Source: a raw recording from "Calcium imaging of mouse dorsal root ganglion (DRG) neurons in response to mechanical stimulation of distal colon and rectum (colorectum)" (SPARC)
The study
The authors record mouse dorsal root ganglion (DRG) neurons supplying the distal colon and rectum (colorectum), to characterise their responses to mechanical and chemical stimuli and map where they lie. Ganglia stay connected to the colorectum ex vivo in warm Krebs solution; VGLUT2 sensory neurons express GCaMP6f (brighter when calcium rises).

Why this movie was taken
It is one of many recordings in the collection, not chosen for its content, so it may be uneventful. It shows the T12 ganglion of mouse 20200917 (saline group), widefield. From the file name, the stimulus is graded colorectal distension (steps from 15 to 60 mmHg); onset times are not recorded. Left: fluorescence as deposited, reduced in size. Right: same field, aligned, each spot's rise over its baseline relative to its surroundings (black none, white 8%), lightly smoothed in space and time. This panel hides field-wide changes; focus shifts, movement or debris can light it up, and rings or crescents are probably dust. Only a small share of the neurons serve the colon. 175 frames, one in 7 of 1225, so brief events can be missed; no time stamps (complete recordings last about 30 to 35 s); scale unknown.

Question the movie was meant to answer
Do any neurons in this ganglion change calcium during colorectal distension, and if so which, when and for how long?

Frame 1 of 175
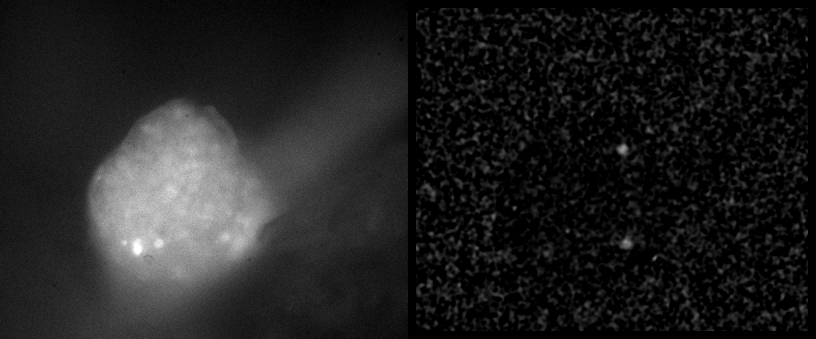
The T12 dorsal root ganglion is a compact cluster of sensory neuron cell bodies, seen here with a paler nerve trunk leaving one side. Each neuron sends one branch to the periphery and another toward the spinal cord. A minority at this level reach the colorectum through the splanchnic nerves, whose somata lie in T10 to L1 (PMC6288476). When distension stretches the gut wall, mechanically gated channels depolarise the endings, and spikes travel up the axon and invade the soma. There, voltage-gated channels admit calcium, which GCaMP6f reports as a rise lasting far longer than the spikes themselves. In lumbosacral ganglia, some colorectal afferents respond at every pressure from 15 to 60 mmHg and others only from 30 mmHg upward (PMC6513768), so graded steps could recruit cells in sequence.

At the start the ganglion is mostly quiet: its packed somata give an even resting glow. A few very bright cells near the margin away from the nerve show no matching rise, so they probably have high resting calcium or heavy indicator expression, or are unhealthy; the brightest is saturated, which could hide a rise. Two soma-sized spots on the nerve side, one of them beside a brighter cell, already stand above baseline. They may be spontaneously active or decaying from earlier firing; with stimulus onset unknown, neither can yet be tied to distension.

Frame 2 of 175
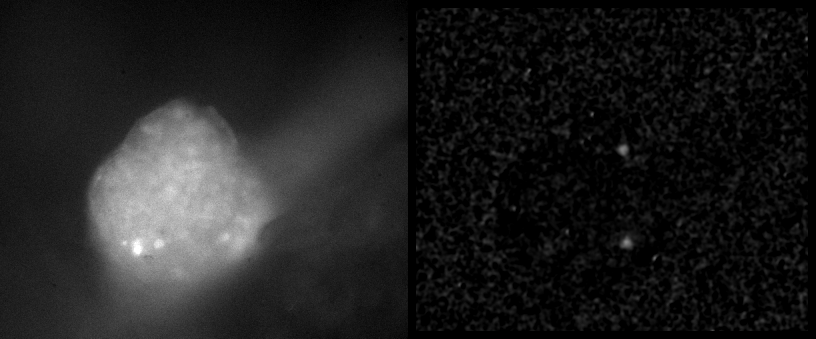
The ganglion stays quiet over this interval, roughly 0.2 s if the recording has the usual length, and no further neuron rises above baseline. The same two soma-sized spots on the nerve side remain raised in the same places and at about the same strength, while the faint speckle around them reshuffles. That persistence argues against random noise, although the smoothing over time carries some signal from one frame to the next.

If they are neurons, their calcium is being held up or is falling too slowly to see here. Either fits a sensory soma: ongoing spikes would keep refilling it, and after a burst, pumps and mitochondria usually need longer than this to clear the load. A slight focus offset at a bright cell could also look this steady. Neither spot shows an onset, so there is still no link to distension. The small curved mark near the lower spot is probably dust.

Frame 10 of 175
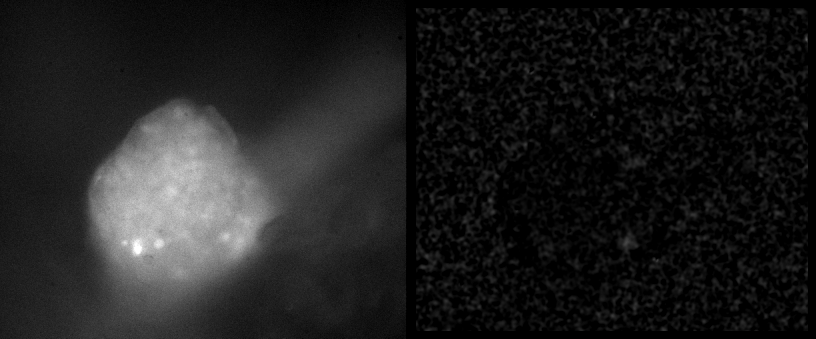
The two raised spots lose signal over roughly 1.5 s, so if they are neurons they are now clearing calcium from earlier firing. This favours decay over sustained spiking. The upper spot, near the nerve exit, falls to less than half within about 0.8 s and is almost lost in the speckle by the end, while the lower one fades more gradually and still holds about half its rise. Plasma-membrane pumps, the endoplasmic reticulum and mitochondria would all be removing calcium, and a slower fall could mean a larger load or a few late spikes.

The whole ganglion also moves. About 1.5 s into the recording it shifts toward its nerve side by roughly a fifth of a soma diameter and stays there. The faint rim along the far margin and the small dust-like marks fade with that shift, but the two spots were already falling before it, so movement does not explain their decay. The nerve links the ganglion to the gut, so a distension step could have tugged it; that is a guess.

No other neuron shows a convincing rise. Any activity in these two began before the recording, so neither gives evidence of recruitment by distension.

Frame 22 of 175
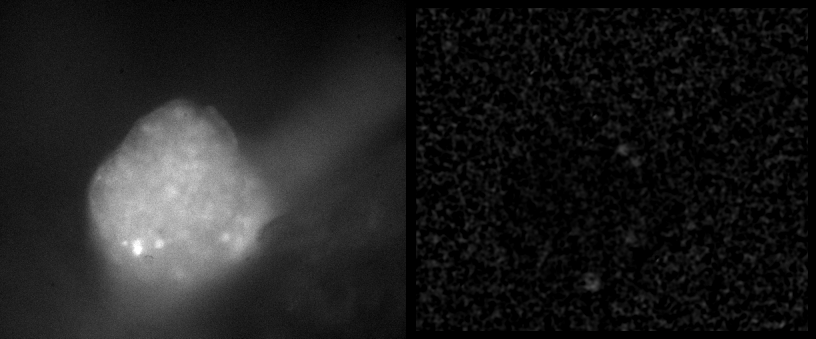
A first candidate onset appears: a soma-sized patch at the ganglion margin opposite its apex, beside a slightly brighter cell, emerges over the last second of this roughly 2 s interval and is strongest in the current frame. If it is a neuron, spikes have probably just opened its voltage-gated calcium channels. Its slightly hollow shape would fit GCaMP6f excluded from the nucleus, but dust can also look ring-like, so its time course must decide.

The upper nerve-side spot, nearly lost earlier, roughly doubles again next to a second weak patch that had stayed steady. This weakens my reading of simple decay: renewed firing or two neighbouring cells would each fit. The lower nerve-side spot keeps fading, consistent with continued clearance.

The ganglion has held nearly still since its earlier shift toward the nerve, so movement is an unlikely cause of the new patch, although the brightest marginal cell flickers once just before it. The patch starts about 2 s after that shift. If the shift marks a pressure step, this neuron could be responding to it with a delay, but the stimulus time is unknown and the change is small.

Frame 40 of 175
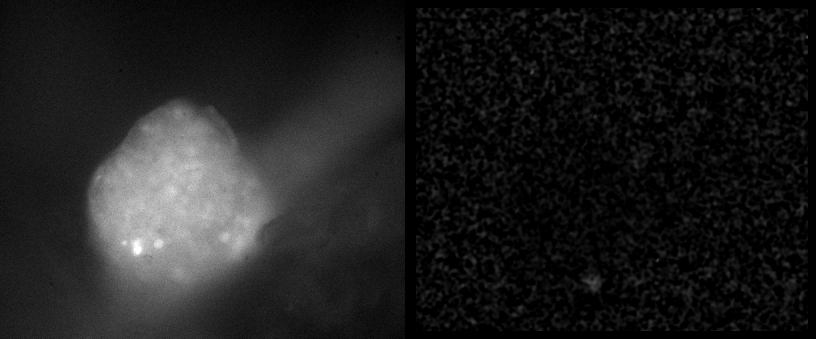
The neuron at the margin opposite the apex reaches its peak and begins to clear its calcium. Its signal climbs for nearly another second, holds near its peak for about 1.5 s, then falls, but it still keeps more than half of its rise in the current frame. A spike train lasting a second or two would do this: calcium channels load the soma, and pumps and mitochondria gain on entry once firing slows. The patch also fills in to a compact soma shape, which makes dust less likely.

The whole ganglion slips part of the way back toward its starting position for about 1.5 s and then returns. The neuron starts to fade close to the beginning of that slip. If the ganglion is being tugged by the distended gut, this could be a brief release between pressure steps, with the neuron's firing slowing as the wall relaxes; one coincidence cannot show it.

The paired spots near the nerve exit fade too, the one nearer the nerve lasting slightly longer, which hints at two separate cells. The lower nerve-side spot sinks into the speckle.

The marginal neuron is now the best candidate responder, but spontaneous firing fits equally well.

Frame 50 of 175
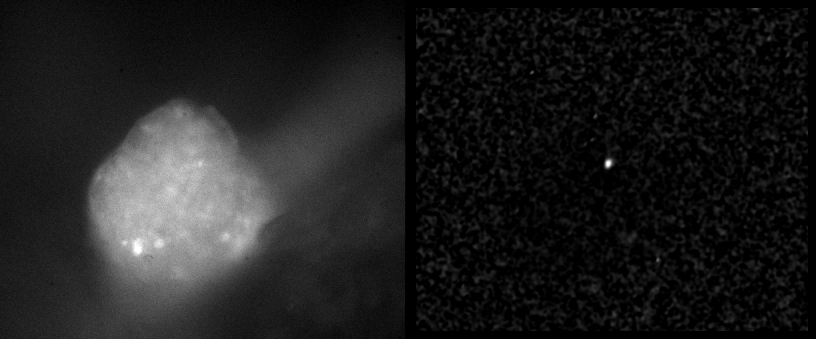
A neuron inside the ganglion, in the half nearer the apex and toward the nerve, now fires and produces the clearest event so far. Its soma calcium is first detectable about 1 s before the current frame, then climbs over about half a second to at or above the 8% ceiling. The cell also becomes visible as a small bright point in the fluorescence as deposited. A brief, dense spike train opening its calcium channels is the likely cause. The ganglion has just settled back into its shifted position and holds still while this compact, steep rise develops, which argues against tissue movement.

The marginal neuron fades steadily over the same interval, keeping a distinct signal for about another second before sinking toward the speckle.

The second neuron starts as the first finishes, and about 1 s after the ganglion is pulled back toward its nerve. Different pressure thresholds or adaptation could produce this order if that pull marks a new step, but independent spontaneous firing is just as possible. A faint patch near the lower nerve-side cell barely exceeds the noise.

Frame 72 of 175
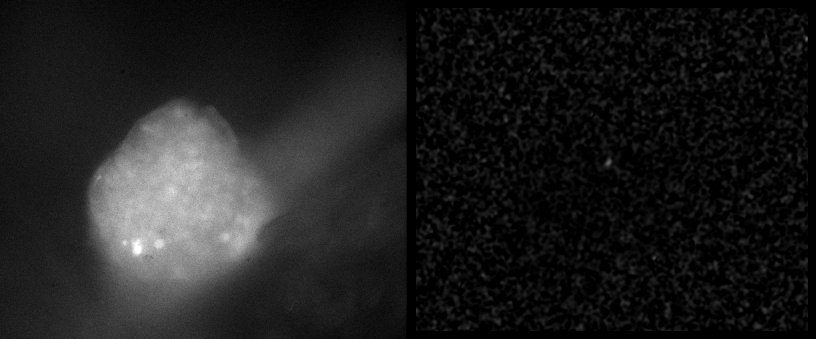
The inner neuron fires, slows and clears most of its calcium, completing a second single transient. In the fluorescence as deposited, which is not clipped at this cell, its soma peaks at about 13% above its surroundings soon after the rise, sags to about 10% and stays there for about 1 s. It then falls steeply, to about a quarter of its peak by the current frame. The shoulder during the sag suggests that some spiking continued after the first dense burst, because calcium would otherwise have fallen smoothly. The later fall means that spiking slowed or ended and that pumps and mitochondria then outpaced entry.

The neighbouring somata stay quiet, so this looks like one cell's activity, not spread through the ganglion or tissue movement.

The ganglion slips back toward its starting position again, late in the interval, within about half a second of the start of the neuron's steep fall. This repeats the slip seen as the marginal neuron faded. If each slip is a release of pressure, both neurons fired while the gut was stretched and slowed as it relaxed. A spontaneous burst that happened to end then remains possible; repeated firing at later steps would help to decide.

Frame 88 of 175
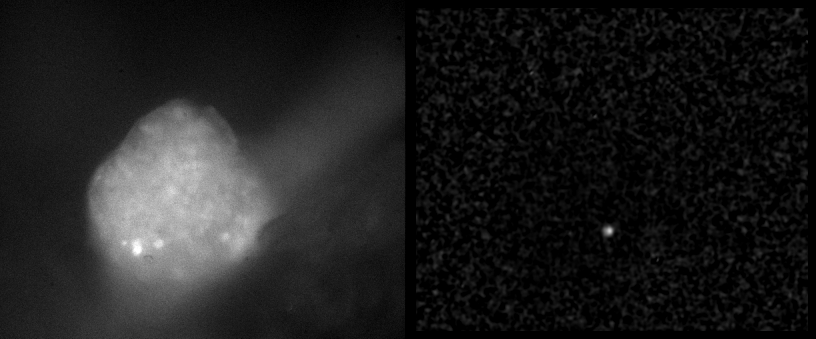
A third neuron now fires in the half of the ganglion away from the apex, between the brightest marginal cells and the lower nerve-side cells. Its soma is indistinguishable from background until about 1 s before the current frame, then brightens steeply towards the 8% ceiling. Spikes reaching this soma have probably opened its voltage-gated calcium channels, and entry still outpaces removal. The round, compact rise starts about 2 s after the ganglion has moved back into its shifted position and while it holds still, which argues against tissue movement.

The inner neuron meanwhile loses nearly all of its remaining signal over about 1.5 s and stays silent. The ganglion is quiet for only about half a second between the two, so they look like separate single-cell activations.

One neuron has now fired during each of the last three periods in which the ganglion was held toward its nerve. Successive thresholds during graded distension could produce this order, but a simple threshold would make the earlier cells fire again at higher pressure, and neither the marginal nor the inner neuron does so here. Adaptation, or unrelated spontaneous firing, would fit better. A tiny streak near the lower nerve-side cells persists and is more like dust than a soma.

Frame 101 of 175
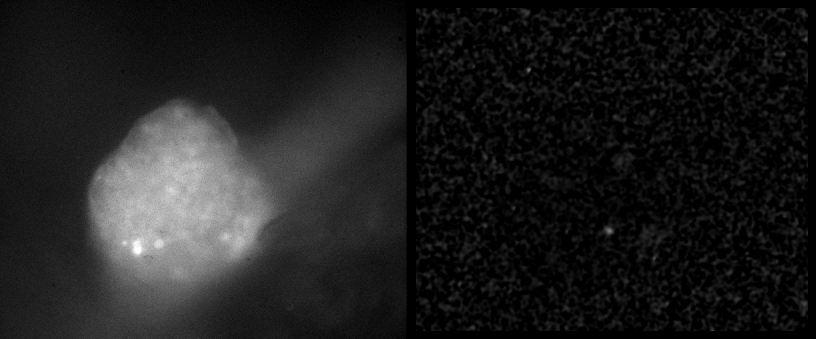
The third neuron stops firing intensely and starts to clear its calcium, so this is another single transient. Its soma peaks at about 8% above its surroundings within roughly half a second, stays there only briefly, then dims steadily over the next 1.5 to 2 s to a weak but still distinct spot. Entry through calcium channels has probably fallen below removal by pumps and mitochondria. Unlike the inner neuron, it shows no shoulder on its fall, which suggests a single shorter burst.

A soma at the nerve-side margin, just outward of the lower nerve-side cells, also begins to stir. Its signal grows over about 2 s to a small rise of about 2%, then starts to sag as the ganglion once more slips back toward its starting position. The slip could distort so weak a signal, but the same soma did not change during the two earlier slips, so a few spikes are more likely.

A faint haze, wider than one soma, develops around the lower nerve-side cells, and a similar patch shows nearer the nerve exit in the current frame. Deep, out-of-focus neurons could blur this way, and neither patch is a convincing response.

Whether distension drove the third neuron or it fired spontaneously remains open.

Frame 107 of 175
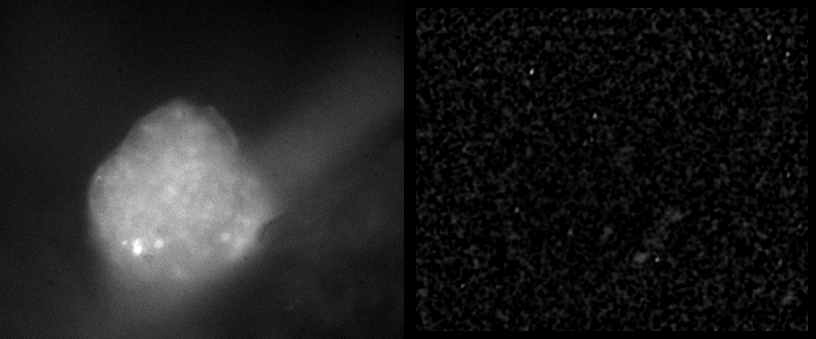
The third neuron clears about half of its remaining calcium over roughly 1 s, its soma fading from a distinct spot to a faint trace. No second burst interrupts the fall, so removal by pumps and mitochondria still outpaces entry. The small rise at the nerve-side marginal soma falls almost to baseline.

The whole ganglion then jerks toward its nerve side by about a quarter of a soma diameter, the largest shift so far. Pinpoint specks light up together across the field at that moment, several of them well outside the tissue; they are dust left behind by the moving ganglion. Another distension recording of this ganglion shows the earlier shifts and this one at the same points in time, to within about 0.2 s. So regular a sequence is unlikely to be random drift. It probably reflects the timed pressure steps tugging the ganglion through its nerve, with this as the strongest, though no pressure trace confirms it.

In the last 0.2 to 0.4 s, an elongated band appears along the nerve-side margin, as a displaced tissue edge would. The compact patch at one end lies on the marginal soma that stirred earlier, so it may be that neuron starting to fire again; whether it outgrows the specks will matter.

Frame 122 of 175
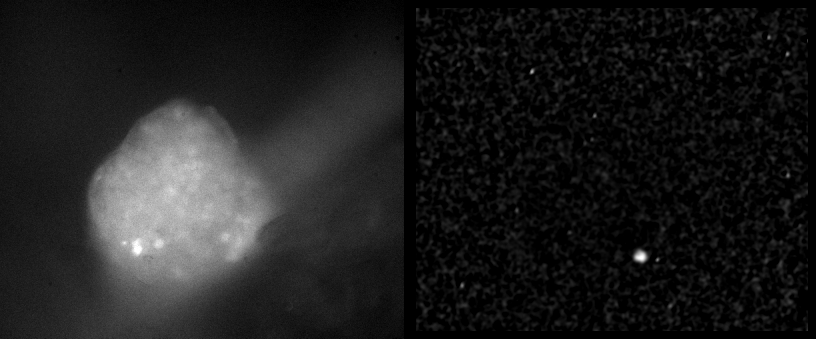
A fourth neuron now fires, at the nerve-side margin just outward of the lower nerve-side cells. It is the soma that stirred weakly a few seconds ago. Its calcium starts up within about 0.4 s of the ganglion's large jerk toward the nerve, climbs to about 5%, sags to between 3 and 4%, then rises over the last 1.5 s past the 8% ceiling in a round, soma-sized spot.

A few early spikes followed by a denser train would load the cell this way. The ganglion holds its shifted position throughout, and the dust specks outside the tissue persist without growing, so movement does not explain the later climb. The elongated band beside the soma fades, as a displaced tissue edge might.

The third neuron's trace sinks into the speckle, so again one cell peaks as another falls silent. The close timing fits a neuron driven by the strongest distension step, after a weaker response to the step before it. That would be graded recruitment in one cell, but the pressure is inferred only from the ganglion's movement, and spontaneous firing remains possible.

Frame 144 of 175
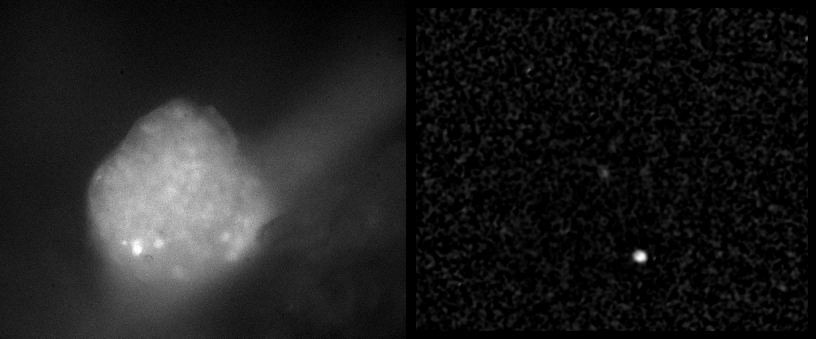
The fourth neuron keeps its calcium high, the longest sustained rise so far. In the fluorescence as deposited, which is not clipped at this cell, its soma peaks at about 13% above its surroundings, sags slightly and holds at about 11.5% or more. It has been at or above the display ceiling for roughly 4 s, so continued spiking is probably keeping calcium entry in step with removal.

Midway, the ganglion slides back toward its starting position and the dust specks outside the tissue fade, yet this soma hardly changes. That is strong evidence that its signal is not movement. In other studies, slowly adapting colorectal afferents fire through a maintained distension. If the slide marks the release of pressure, this neuron goes on firing after the stretch has ended, so afterdischarge or spontaneous tonic firing would fit better than a simple slowly adapting response.

Two weaker signals join it. A soma near the ganglion's centre brightens slightly from early in the interval and then steps up to about 2% or more over the last second. It lies about one soma diameter from the inner neuron, whose own site stays near baseline, so it is probably a neighbour. A faint patch near the nerve exit rises to about 2% and weakens a little.

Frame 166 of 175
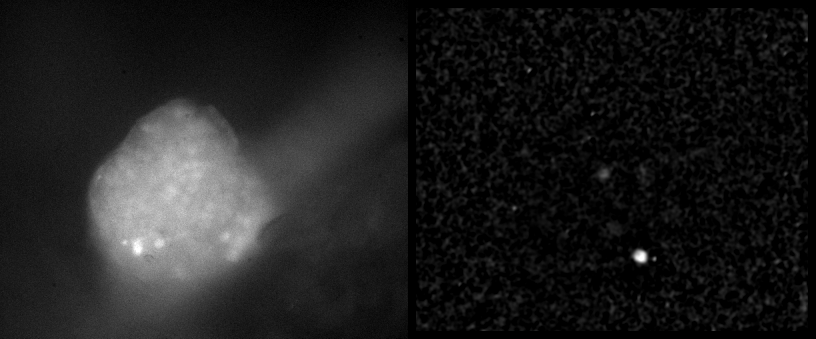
The fourth neuron stays loaded with calcium for about another 4 s, so its soma has now held above the 8% ceiling for roughly 8 s, with only a shallow sag from its early peak. The inner and third neurons lost most of their signal within about 2 s once they began to dim, so slow clearance alone looks unlikely here, and continued spiking probably keeps calcium entering as fast as it is removed. The ganglion creeps slowly back to near its starting position meanwhile, so if its movement follows gut stretch, this firing no longer depends on it. Afterdischarge or spontaneous tonic firing would each do this.

The neuron near the ganglion's centre holds a weak but steady rise of 2 to 3%, in one soma-sized place and well above the spread of other sites in the ganglion. It is probably firing sparsely, or is an active cell blurred by depth. It overlaps in time with the fourth neuron, unlike the earlier one-at-a-time events.

The patch near the nerve exit comes and goes at 1.5 to 2%. A fainter, broader haze overlaps the site of the third neuron for the last 1.5 s; a weak return of that neuron or a blurred neighbour could cause it, and it is not yet a response.

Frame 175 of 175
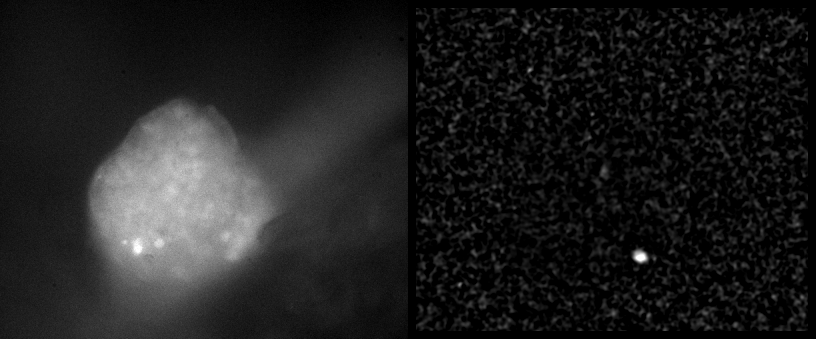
The fourth neuron still holds its calcium high when the recording ends, about 10 s after passing the 8% ceiling. In the unclipped fluorescence as deposited, its soma stands at 12 to 13% above its surroundings, as high as at its early peak, so there is no hidden decline. Continued spiking probably still balances removal by pumps and mitochondria.

The central neuron keeps its weak rise near 3% for most of this last 1.6 s or so, and the patch near the nerve exit strengthens to a similar level for about a second. Sparse firing in deep cells could explain both, since the ganglion is nearly still. Both weaken in the last few frames, but noise also rises across the whole field at the very end, so this is poor evidence of clearance. The haze at the third neuron's site vanishes early without becoming a response.

Overall, four neurons show clear rises, three brief and one sustained, and a fifth near the centre shows a weak sustained one. The brief responders each fired once and did not fire again later, which argues against simple recruitment by rising pressure; in lumbosacral ganglia, afferents that respond at a low step also respond at the higher ones (PMC6513768). Spontaneous firing cannot be excluded.

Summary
Colorectal sensory neurons convert gut-wall stretch into spikes that travel to the soma. Voltage-gated channels there admit calcium, which GCaMP6f reports until pumps and mitochondria remove it. In this T12 ganglion most somata stayed quiet. Taking the recording as about 33 s, two weak nerve-side spots were raised at the start and faded over the first few seconds; the one near the nerve exit briefly returned. Four neurons then rose in turn. A marginal neuron produced a small transient from about 3 to 9 s. An inner neuron rose at about 9 s, peaked at about 13% and had mostly cleared by 13.5 s. A third rose at about 16 s and faded to a trace by 20 s. A fourth stirred weakly at 17 to 19 s, rose again from 20 s, passed 8% by 23 s and held 11 to 13% to the end, so it was probably still firing. A central neuron joined it from about 23 s with a weak, steady rise of 2 to 3%. The ganglion itself shifted in a regular sequence, probably tugged by the gut.

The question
The movie answers this partly. Four neurons clearly changed calcium. Three rose briefly: the marginal neuron (frames 16 to about 50), the inner neuron (about 45 to 80) and the third neuron (about 83 to 110). The fourth, at the nerve-side margin, rose weakly at about frames 90 to 103 and strongly from 106, and stayed high from 122 to 175, at least 10 s. A fifth, near the centre, rose weakly from about 121 to the end. Frames 55, 90, 122 and 175 are the clearest, because the signal is compact and soma-sized.

Pressure was not recorded, but the ganglion's position gives an indirect clock. It was held toward its nerve in four periods of about 4.5 s (frames 8 to 31, 40 to 64, 73 to 97 and 106 to 130), with the largest shift in the last. Another distension recording of this ganglion shows the same sequence within a frame or so. Published work from a similar preparation used four 5 s steps (PMC6513768), so these are probably the pressure steps. Each of the four clear neurons began to rise within one of these periods. That makes a distension response plausible for them, but the clock is inferred and spontaneous firing cannot be excluded.

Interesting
1. The three brief neurons each fired in one probable step and stayed silent in the later, larger ones. Lumbosacral afferents that respond at a low step also respond at higher ones (PMC6513768), so simple threshold recruitment fits poorly. Many splanchnic mesenteric afferents adapt rapidly (PMC6288476), and adaptation, gut contractions or spontaneous bursts could each explain single firing. I am confident that they did not fire again at a visible level, not of the cause. Repeated, timed steps with spike recording from the same axons would test it.

2. The fourth neuron rose weakly late in the third probable step, sagged, and rose again within about 0.4 s of the largest shift, but did not fall when the ganglion slid back at about frame 130. Afterdischarge following strong stretch, or tonic firing that began by coincidence, would both fit. Movement does not explain it, because the soma ignored the earlier shifts. Synchronised pressure traces and a longer recording would separate these.

3. The brightest marginal cells showed no convincing rise. They could be unhealthy, calcium-loaded, heavily labelled or simply not colonic. The brightest is saturated in this display, so a rise there could be hidden; its less bright neighbours are not. Nerve stimulation, a viability dye and retrograde tracing from the colorectum would help.

